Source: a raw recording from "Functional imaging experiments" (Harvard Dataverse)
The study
27 tethered adult Drosophila, each with one mushroom body output neuron type labelled (MBON03, MBON04 or MBON22), were recorded by two-photon microscopy in five 5-minute trials: alone, before, during, 1 h after and 2 h after a second fly entered the arena. The alone trial is each fly's control.

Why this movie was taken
It is trial 5 for one MBON22 (MBON-calyx) female, inferred from the label "iso" to be single-housed, head-fixed on an air-supported ball; the second fly is still present. It is one of many routine recordings, not chosen for its content. Three panels show one field: top, green, GCaMP6s (calcium); middle, GCaMP6s dF/F, black (0 or less) through purple and orange to pale yellow (1.5 or more), F0 being each pixel's 20th percentile, with dim pixels damped; bottom, magenta, tdTomato, a calcium-insensitive structural marker. Single plane, 0.386 µm/pixel, orientation unknown; 300 frames 1.00 s apart, each a mean of 8 raw frames, aligned on tdTomato and smoothed. No timed stimulus; walking and encounters are not shown. Focal drift, deformation and bleaching are uncorrected, so changes shared with tdTomato may not be calcium. The authors excluded the first minute because laser-scanning onset appeared to affect fluorescence. Brightness is not comparable between movies.

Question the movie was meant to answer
Does calcium in MBON22 neurites change over these five minutes, and if so when, where, and independently of tdTomato?

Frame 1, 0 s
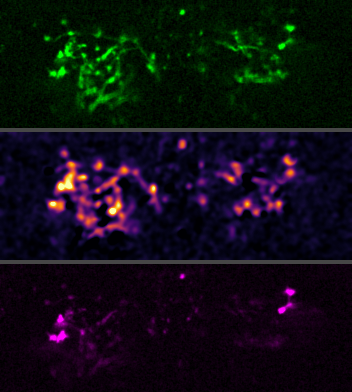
MBON22 is a mushroom body output neuron with one cell per hemisphere. From other work, its dendrites lie in the calyx, pedunculus and lateral horn, its axon terminals reach the crepine on both sides (PMC4273437), and Kenyon cells synapse onto it in the calyx (PMC6063995). Firing and synaptic drive let calcium into its neurites, brightening GCaMP6s, while tdTomato reports structure. The experiment asks whether that calcium changes in a singly housed female two hours after another fly joined her, through social cues, walking or internal state, none of which are shown.

The optical section cuts two branched, varicose arbors, one denser, with centres about 66 µm apart. Compact tdTomato-rich clumps sit on the outer side of each, so they are probably left and right counterparts. Bilateral axon terminals would fit, but dendrites cannot be excluded. Fine neurites are clear in GCaMP6s and faint, though measurable, in tdTomato.

GCaMP6s starts well above its later low level in both arbors, strongest in scattered varicosities of the denser one. This may be elevated calcium, but an isolated punctum bright in tdTomato is also raised, and below-baseline patches beside neurites suggest their position differs from later. Scan onset and subsequent bleaching could also contribute, so activity is not yet established.

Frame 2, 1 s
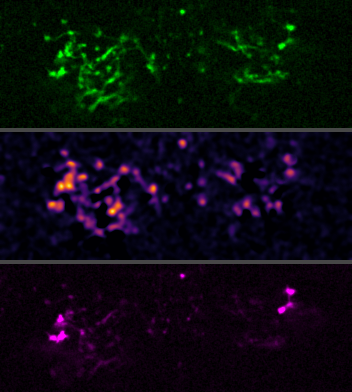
MBON22's GCaMP6s signal falls within one second across both arbors, by about 18 and 16%, and its varicosities drop from saturating to mid-range dF/F. Fine-branch tdTomato falls less, by 9% in the denser arbor and 1% in the sparser, so GCaMP6s is losing signal faster than structure.

The loss is not confined to the arbors' fine neurites. GCaMP6s drops by 11 to 14% in the tdTomato-rich clumps, whose tdTomato holds nearly steady, and by 13% in the isolated punctum. A fall spread over such different structures could be GCaMP6s bleaching or entering a dark state as scanning begins. Calcium being pumped out and buffered after an earlier rise would also fit, since GCaMP6s decays over about a second or more, and a drop shared by two arbors would then suggest a common drive fading, perhaps in response to the laser switching on.

Below-baseline gaps between neurites widen slightly and the lower branches change outline, so a small tissue or focal shift probably contributes. Calcium decay remains possible but unproven.

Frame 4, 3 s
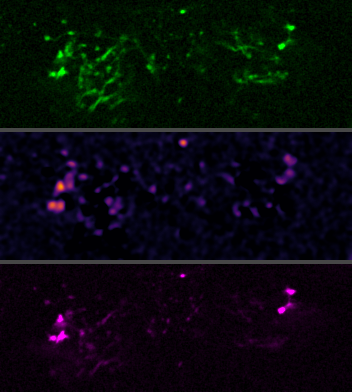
MBON22 probably loses real calcium signal here. GCaMP6s in the fine neurites falls by a further 29 and 26% in the two arbors between 1 and 3 s, while the same neurites lose 16 to 17% of their tdTomato. In the tdTomato-rich clumps GCaMP6s falls by only 2 to 4%, and in the isolated punctum both channels lose 10%. The fall is therefore now concentrated in fine, varicose branches. That fits calcium clearance reported by slow GCaMP6s with little new drive, although the accompanying tdTomato loss shows that bleaching or a focal shift supplies part of it.

The fly's other trials show a related loss of GCaMP6s relative to tdTomato within seconds of scan onset, weakest when the second fly had just been let in. The trigger is therefore probably the start of scanning rather than a social event, whether the neuron is responding to the laser or the sensor is entering a dark state.

The residual dF/F sorts by structure, strongest in the clumps beside both arbors and the isolated punctum. These probably contain fluorescence that tracks calcium poorly, such as aggregated protein or autofluorescence, so their persistence shows no sustained activity.

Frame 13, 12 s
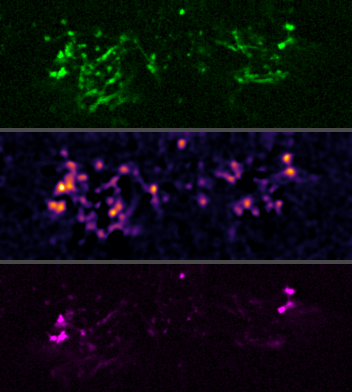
MBON22 undergoes the clearest GCaMP6s-specific change so far, probably a calcium rise, at 11 to 12 s. GCaMP6s first reaches its minimum near 5 s, recovers partly at 6 to 7 s with a smaller tdTomato rise, and is low again at 9 to 10 s. It then jumps by 36% in the denser arbor's fine neurites and 27% in the sparser within one second, while their tdTomato gains 14 and 6%. The denser arbor's interior varicosities gain strongly.

Movement contributes. The isolated punctum brightens by over 20% in both channels between 10 and 12 s, and a spot between the arbors fades in both, so the section has shifted in depth. Yet the punctum's two channels change equally while the neurites gain about a quarter in GCaMP6s relative to tdTomato. The tdTomato-rich clumps gain only slightly more GCaMP6s than tdTomato.

Bleaching cannot reverse like this under continued scanning, which makes a transient drop and return of calcium more likely. The fly's other trials show a comparable recovery some 10 to 15 s after scanning begins, so adaptation to the laser, perhaps a visual or arousal response, is a better explanation than spontaneous Kenyon cell drive. The cause itself is not shown.

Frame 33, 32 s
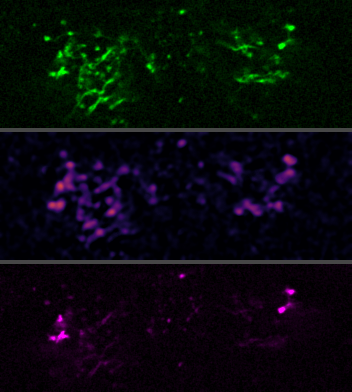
MBON22 probably regains calcium slowly rather than firing repeated events. GCaMP6s relative to tdTomato in the fine neurites climbs by nearly a fifth in the denser arbor and about a tenth in the sparser between 12 to 15 s and 29 to 32 s. Recovering calcium, perhaps as the scan-onset response adapts, would do this; faster tdTomato bleaching could account for some of it.

The quicker swings have another main cause. dF/F is low near 15 s, high at 16 to 20 s, lower at 21 to 24 s, high at 29 s and falling by 32 s, and the fine neurites' tdTomato follows. In the denser arbor's clumps the fall from 29 to 32 s is 13% in both channels. The isolated punctum rises and falls almost equally in both channels, and a spot between the arbors moves in opposition: from 22 to 29 s the punctum gains over 20% while the spot loses over 40%, and by 32 s the spot has more than doubled. Opposite changes in two structures, each matched in tdTomato, mean the section is moving through the tissue. The denser arbor's lower branches also sharpen and rearrange by 32 s. A small calcium component beneath these swings cannot be excluded.

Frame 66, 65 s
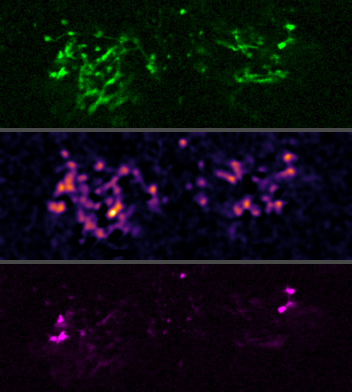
MBON22 shows no secure calcium event here; the section moves through its arbors while underlying GCaMP6s stays nearly level. dF/F reaches a low at 40 to 41 s, jumps by 42 s, is high near 48, 54 and 65 s and lower at 60 s, in both arbors. Fine-neurite tdTomato rises and falls alongside: between 54 and 60 s the denser arbor loses 12% in GCaMP6s and 15% in tdTomato, and between 60 and 65 s it gains 7 and 6%. GCaMP6s relative to tdTomato drifts up by only about 8% across the whole interval.

The rise from 40 to 48 s has the best claim to a calcium part, since GCaMP6s gains somewhat more than tdTomato in both arbors and their clumps. Even there the isolated punctum rises by over 40% in both channels while the spot between the arbors loses about half, marking a large depth shift.

The interior varicosity of the denser arbor that nears saturation at 54 and 65 s follows tdTomato too, losing 14% in both channels between those peaks, so favourable focus explains it better than repeated strong drive. Walking could move the brain and also alter input to MBON22, but it is not shown.

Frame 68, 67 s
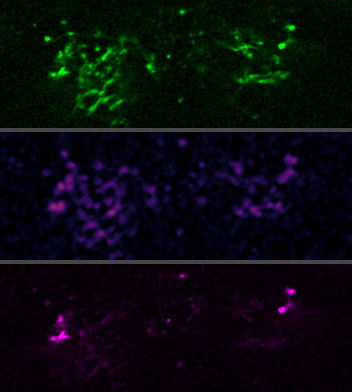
MBON22's apparent elevation ends because the section slips back in depth, rather than because calcium demonstrably clears. Between 65 and 67 s fine-neurite GCaMP6s falls by 12% in the denser arbor and 4% in the sparser, while tdTomato in the same neurites falls by 8% in each. The tdTomato-rich clumps lose 12 to 13% in both channels.

Two other structures give the movement away. The isolated punctum dims by just over 20% in both channels, and the spot between the arbors brightens by over 50% in both. Below-baseline gaps close and the lower branches sharpen in the same two seconds. The denser arbor's interior varicosity also dims in both channels during the first second, 6% in GCaMP6s and 11% in tdTomato, so its steep dF/F fall is positional.

The slightly larger GCaMP6s loss in the denser arbor is not repeated in the sparser one, so it gives no sign of a shared calcium decay. A brief movement bout could displace the brain this quickly, but walking is not shown.

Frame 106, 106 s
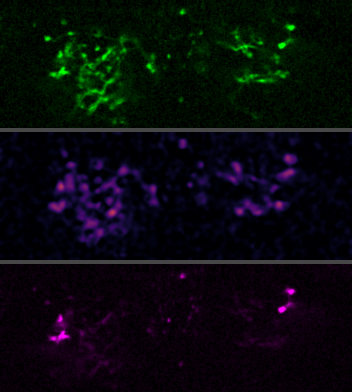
MBON22 probably holds steady calcium from 67 to 106 s while its position fluctuates. GCaMP6s relative to tdTomato in the fine neurites varies by only a few percent, so there is neither a new event nor a clear clearance phase. Steady drive, or none, would look the same, because a constant calcium level cannot be read from this ratio.

dF/F is far less even. It dips briefly near 73 s, is back up by 80 s, and dips again near 90 and 103 s, with partial recoveries between. Fine-neurite tdTomato accounts for the rise from 73 to 80 s: the denser arbor gains 11% in GCaMP6s and 14% in tdTomato, the sparser 7% in each. The clumps gain more GCaMP6s than tdTomato, so a small calcium contribution there is possible, but fine neurites give no support.

The spot between the arbors fades by about a quarter to a third as the neurites brighten, and the thin process to the denser arbor's side cluster comes and goes, both as expected if depth varies. What appears as a moderate, sustained elevation is mostly the distance from a baseline set by dimmer moments, not proof of ongoing Kenyon cell drive.

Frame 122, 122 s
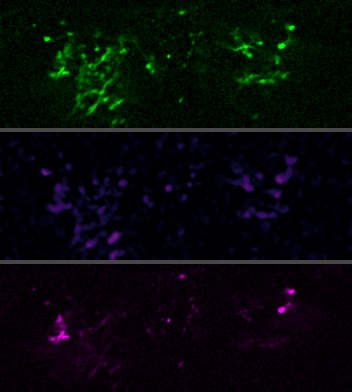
MBON22's two brief elevations in this interval are probably displacement, with no clear calcium event beneath them. dF/F is raised near 109 s, low by 111 s, higher at 114 s, and low from 117 to 122 s in both arbors. tdTomato repeats the course. From 111 to 114 s fine-neurite GCaMP6s rises by 12 and 8% in the two arbors and tdTomato by 9 and 8%; from 114 to 117 s GCaMP6s falls by 13 and 6%, tdTomato by 11 and 9%. The clumps' tdTomato changes at least as much as their GCaMP6s.

The depth signs are strong. The isolated punctum rises by about half at 114 s and falls by about a quarter by 117 s in both channels, while the spot between the arbors does the opposite. The lowest branches of the denser arbor stay relatively raised at the 111 and 122 s lows, as the thin process to its side cluster fades.

Between 117 and 119 s GCaMP6s hardly changes, and the slight further decline by 122 s is matched by tdTomato. The ratio of the two stays within a few percent, so intermittent Kenyon cell drive is not needed to explain this passage, although a weak event under the movement could be missed.

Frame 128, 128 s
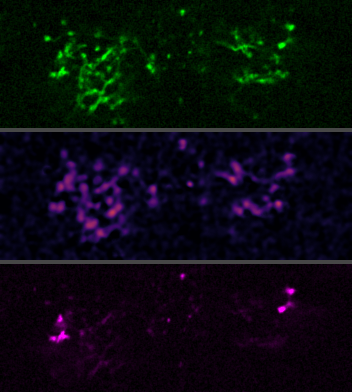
MBON22 brightens again by 128 s, but its structural marker brightens with it, so a calcium event is not supported. GCaMP6s dF/F recovers weakly at 124 to 125 s, sinks at 126 s, then climbs through 127 and 128 s in both arbors. In the denser arbor's fine neurites GCaMP6s gains about 10% in each of the last two seconds, and tdTomato gains 8 and then 14%. The sparser arbor gains 3 and 9% against 12 and 5%.

The section is moving. Between 126 and 127 s the thin process to the side cluster reappears, the lower branches change outline, the isolated punctum brightens in both channels and a spot between the arbors dims by about a third in both. From 127 to 128 s branch outlines change less, yet tdTomato still rises, so stable outlines do not guarantee a stable focus.

The tdTomato-rich clumps do gain more GCaMP6s than tdTomato at 127 s, but they give back part of that excess a second later. Kenyon cell drive could add a little to this rise without being detectable. A faint increase outside the neurites at 128 s points to an additional field-wide contribution.

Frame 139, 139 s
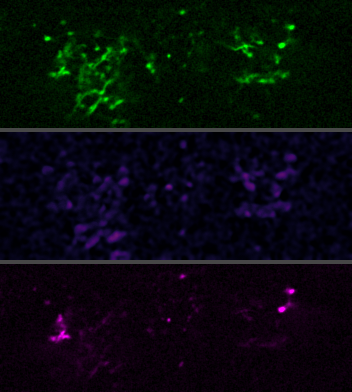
MBON22's bright phase at 128 to 132 s is probably a shift to a favourable depth, followed by a return, rather than calcium entry and two-phase clearance. At the 132 s peak the clumps beside both arbors have gained 12 to 18% in GCaMP6s and 8 to 10% in tdTomato, while fine neurites change by only a few percent in either channel. The denser arbor's interior varicosity gains 14 and 9%. Small GCaMP6s excesses remain, but the sparser arbor's fine neurites do not share them.

The drop at 133 s occurs in both channels: fine neurites of the denser arbor lose 14% of GCaMP6s and 12% of tdTomato, and the clumps 9 to 18% and 12 to 13%. The following decline to 139 s is equally shared.

The isolated punctum rises, then falls through 139 s in both channels, and the spot between the arbors loses up to half its signal by 132 s and then regains it. The lowest branches dim slightly at the peak, the reverse of the rest of the denser arbor, as expected when different depths pass through focus. GCaMP6s relative to tdTomato stays nearly level, so fading Kenyon cell drive is not required.

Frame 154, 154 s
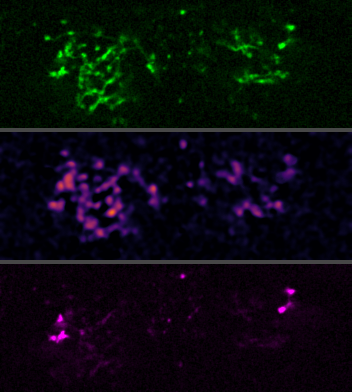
MBON22 may have slightly reduced calcium from about 145 to 151 s, before displacement brightens both arbors at 154 s. During this low, GCaMP6s relative to tdTomato slips by about 5% in the fine neurites of both arbors and rather more in the clumps. From 144 to 151 s the denser arbor's fine neurites lose 9% of GCaMP6s with no tdTomato loss. A lull in drive could do this, but the section is also at a different depth, with a process at the field edge below the denser arbor and a spot between the arbors both bright, so the evidence is weak.

The rise from 151 to 154 s is mainly positional. Fine-neurite GCaMP6s gains 41% in the denser arbor and 23% in the sparser, and tdTomato gains 24 and 26%. The clumps gain about a third in tdTomato as well, and the isolated punctum nearly half in both channels, while the spot between the arbors loses over a third. The side cluster's process reappears and the lower branches change outline.

The denser arbor's GCaMP6s excess partly undoes the preceding lull and could include calcium entry, but the sparser arbor shows none. A shared Kenyon cell burst is therefore not established.

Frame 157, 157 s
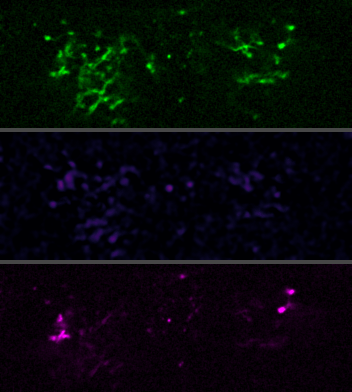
MBON22's brightness at 154 to 155 s ends as the section moves away, with no separable calcium decay. GCaMP6s is nearly unchanged between 154 and 155 s, apart from a gain in the isolated punctum that tdTomato shares. From 155 to 157 s the denser arbor's fine neurites lose 20% in both channels and the sparser arbor's lose 11 and 12%. The tdTomato-rich clumps lose 18 to 25% of GCaMP6s and 18 to 21% of tdTomato.

The isolated punctum dims by about 40% in both channels, and the spot between the arbors nearly doubles. The process to the side cluster fades and the lower branches sharpen and separate. All of this marks a return to another depth, beginning by 156 s, when the punctum has already dimmed by about 15% in both channels.

Calcium pumps clearing a response would lower GCaMP6s without touching tdTomato, so their equal fall argues against clearance as the main process. At 156 s the sparser arbor does lose slightly more GCaMP6s than tdTomato, but by 157 s that difference is gone.

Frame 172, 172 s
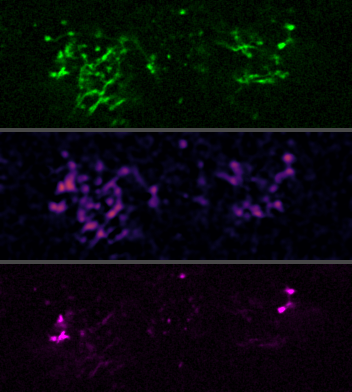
MBON22 gives its best sign since the opening seconds of a real, though small, calcium change: a shallow dip that recovers by 167 s. Between 157 and 162 s fine-neurite GCaMP6s falls by 15 and 11% in the two arbors, while tdTomato falls by only 5% in each. The low lasts to about 166 s. GCaMP6s then rises by 32 and 19% against tdTomato gains of 17 and 9%. Relative to tdTomato, GCaMP6s ends about 10% above the dip in the denser arbor and 5% in the sparser. A brief pause in drive to MBON22, followed by its return, would fit.

Depth remains a rival and explains much of the visible rise. From 165 to 167 s the isolated punctum gains over 50% in both channels, the side cluster's process reappears and the spot between the arbors dims by about a third.

The later fluctuations add little. The partial fall at 169 s and return by 172 s appear in both channels, and although the lower branches look alike at 157 and 172 s, the denser arbor's overall gain between them is 18% in GCaMP6s and 17% in tdTomato. A burst of two calcium events is therefore not supported.

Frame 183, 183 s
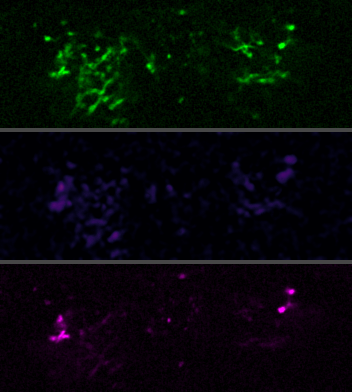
MBON22's calcium probably stays close to constant from 172 to 183 s, although its arbors dim overall. GCaMP6s relative to tdTomato in the fine neurites varies by only a few percent, so clearance and renewed Kenyon cell drive are not demonstrated.

The dip at 174 s and return by 176 s are reversible displacement. The denser arbor's fine neurites lose 9% of GCaMP6s and 10% of tdTomato, then regain 7 and 9%. The isolated punctum loses a quarter and regains over a third in both channels, while the spot between the arbors moves oppositely and the side cluster's process fades and returns.

The slower decline is shared as well. Between 179 and 183 s the denser arbor loses 9% of GCaMP6s and 13% of tdTomato, the sparser 7 and 3%, and the clumps 6 to 7% in both. The isolated punctum again dims by about a quarter in both channels. The sparser arbor's fine neurites lose slightly more GCaMP6s than tdTomato, but the denser arbor shows the reverse, so any calcium component is too small to recognise as a shared event.

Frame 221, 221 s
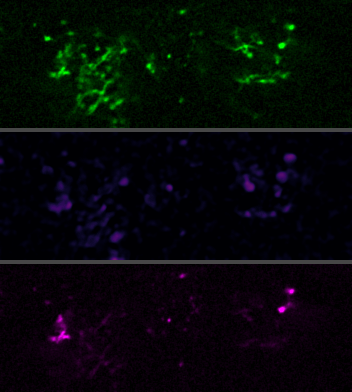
MBON22 changes little in calcium while both arbors move in and out of their best focus. dF/F is raised by 189 s, low near 196 s, raised at 202 s, low through about 208 s, raised at 215 s, briefly highest at 219 s and low again by 221 s. The 189 s rise amounts to 10% of GCaMP6s in each arbor, with tdTomato rising 10 and 8%, and the isolated punctum gains over a third in both channels. The fall to 196 s and the one-second peak at 219 s are shared with the punctum and the clumps in both channels too.

A small exception is the rise at 202 s. GCaMP6s gains 17% in the denser arbor and 9% in the sparser against tdTomato gains of 12 and 1%. A modest calcium increase in both arbors, from stronger Kenyon cell drive, could contribute, but the excess is only several percent and fine tdTomato is faint.

At 208 s the pattern breaks into isolated puncta, including the spot between the arbors, while neighbouring branches stay weak. A milder version remains at 221 s, with the process below the denser arbor raised. This is better explained by depth than by local calcium hotspots.

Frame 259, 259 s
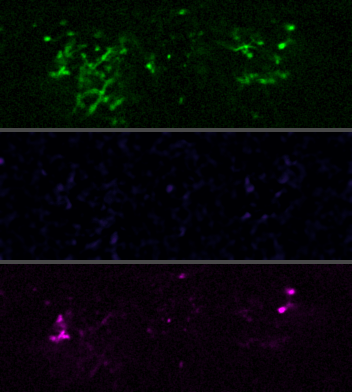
MBON22 may lose some calcium signal between about 238 and 252 s, the main change in this interval. dF/F fluctuates at a modest level to 234 s, is higher at 235 to 238 s, then sinks in both arbors to one of its quietest states and stays there through 259 s. Over the fall, fine-neurite GCaMP6s drops by 27 and 22% while tdTomato drops by 19 and 14%. The clumps lose 24 to 31% against 13 to 18%. Most of the loss is therefore shared, as the isolated punctum's fall by about 30% in both channels confirms, leaving roughly a tenth specific to GCaMP6s.

Weaker drive to MBON22 could explain that remainder, but so could GCaMP6s bleaching or dim branches leaving focus unequally, so the evidence is only suggestive. The continuous outline of the denser arbor at 240 s appears during this decline and probably reflects branch position.

At 234, 246 and 253 s signal concentrates in isolated puncta and the process below the denser arbor while neighbouring branches stay dark, again suggesting displacement. At 259 s these spots subside as the clumps regain brightness in both channels, so the depth has changed again without the arbors recovering.

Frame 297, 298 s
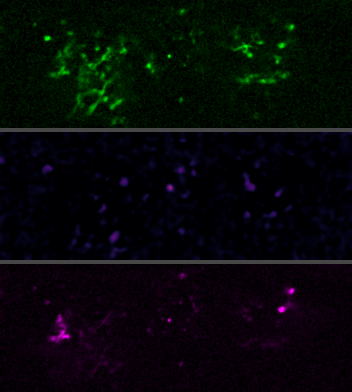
MBON22 stays mostly quiet to 298 s but probably has one small, brief calcium rise near 282 s. Fine-neurite GCaMP6s gains 26 and 21% in the two arbors between 279 and 282 s, while their tdTomato gains 11 and 15%, and both fall back within about three seconds. The denser arbor's interior and lower branches brighten most clearly. The clumps' GCaMP6s dips slightly instead. A short burst of drive to MBON22 would fit a rise in both arbors, but the simultaneous tdTomato gain shows that displacement supplies much of it.

Otherwise fine-neurite GCaMP6s and tdTomato change by only a few percent between 259 and 298 s. In the clumps beside both arbors GCaMP6s falls by 25 to 28%, about twice the tdTomato loss. Because the fine neurites do not share this, GCaMP6s bleaching or a depth change in the clumps is more likely than falling calcium.

Scattered puncta brighten at 265 s, more weakly at 278 s, and again at 292 and 298 s. At 265 s the process below the denser arbor rises with them, and by 298 s a small spot between the arbors emerges in both channels, so displacement is the likelier cause.

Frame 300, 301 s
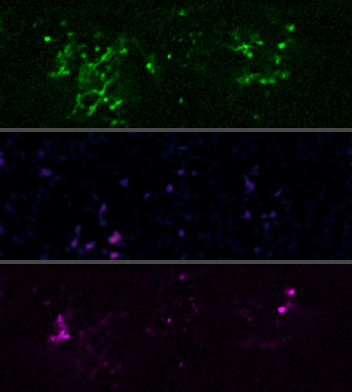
MBON22 probably stays quiet through the last three seconds, with no calcium event shared by the two arbors. The denser arbor's edge clumps and most of its interior remain near or below baseline, and the sparser arbor keeps only the weak scattered GCaMP6s signal it had at 298 s.

The one clear change is local: the denser arbor's lowest branches and the process below it stay weak through 300 s, then gain dF/F together by 301 s. Calcium entry confined to those branches could do this, whether they are dendrites receiving input or parts of an axon terminal. Displacement is likelier, because the lower branches gain about 10% in GCaMP6s and 13% in tdTomato in the same second, sharpen into distinct puncta, and brighten while the isolated punctum and a spot between the arbors dim in both channels. The same branches were also relatively raised during earlier depth shifts. With the recording ending here, whether the signal would have decayed like calcium or spread into another shared event cannot be tested.

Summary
MBON22 gathers Kenyon cell output in the calyx and carries it onward, with terminals in the crepine on both sides of the brain (PMC4273437, PMC6063995); firing and synaptic drive admit calcium, which pumps and buffers then remove. The two branched arbors here are probably left and right counterparts and may be those terminals. Their clearest calcium-like change belongs to the opening: fine-neurite GCaMP6s halved by 5 s, jumped by about a third within one second at 12 s, and then rose slowly relative to tdTomato over the first minute. Most later dF/F peaks and lows, including 54, 65, 114, 132, 155, 172, 189 and 219 s, were matched in tdTomato while other structures changed in opposition, as expected when the section moves in depth. Smaller GCaMP6s-specific changes remain possible: a dip at about 160 to 166 s, a slight excess near 202 s, part of the decline from 238 to 252 s, and a brief rise near 282 s. Bleaching and slow displacement account for much of the later dimming.

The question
Calcium in MBON22 neurites probably changes independently of tdTomato in the first 15 s, in both arbors and mainly in fine branches rather than tdTomato-rich clumps. A comparable GCaMP6s loss and recovery follows scan onset in the fly's other trials, though weakly when the second fly had just been let in. It is therefore more likely a response to scanning, or partly an effect on the sensor, than anything social, and it falls in the minute the authors excluded.

After that minute, large independent events are not supported. Short-term changes in GCaMP6s and tdTomato are strongly correlated (about 0.92 in the denser arbor's fine neurites and 0.79 in the sparser's) and similar in proportional size, leaving their ratio varying by only about 3%. The dip at 160 to 166 s, about 5 to 10% in both arbors, is the best remaining candidate. Weak activity, or constant activity, could still be present. No effect of company or isolation can be judged from one trial.

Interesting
GCaMP6s falls and returns within about 12 s of scanning, under continuous illumination, while the tdTomato-rich clumps change much less. MBON22 may be responding to the laser and then adapting, or the sensor may pass through a dark state. I am fairly confident of the change, less of its cause. Blinding the fly, shielding its eyes, or imaging a calcium-insensitive GFP with the same scan would separate these.

The two arbors rise and fall together, but after the first minute tdTomato does too. Common displacement is sufficient, so their synchrony is not evidence for shared bilateral drive. I am fairly confident of this. Fast volumetric imaging with motion correction would show whether any shared activity is left.

Small GCaMP6s-specific changes at 160 to 166 and 282 s appear in both arbors. They could be a brief pause and a brief burst of drive, or unequal focus of the two labels. Confidence is low. Volumetric imaging with ball tracking, while silencing Kenyon cells, would test whether these survive and what drives them.

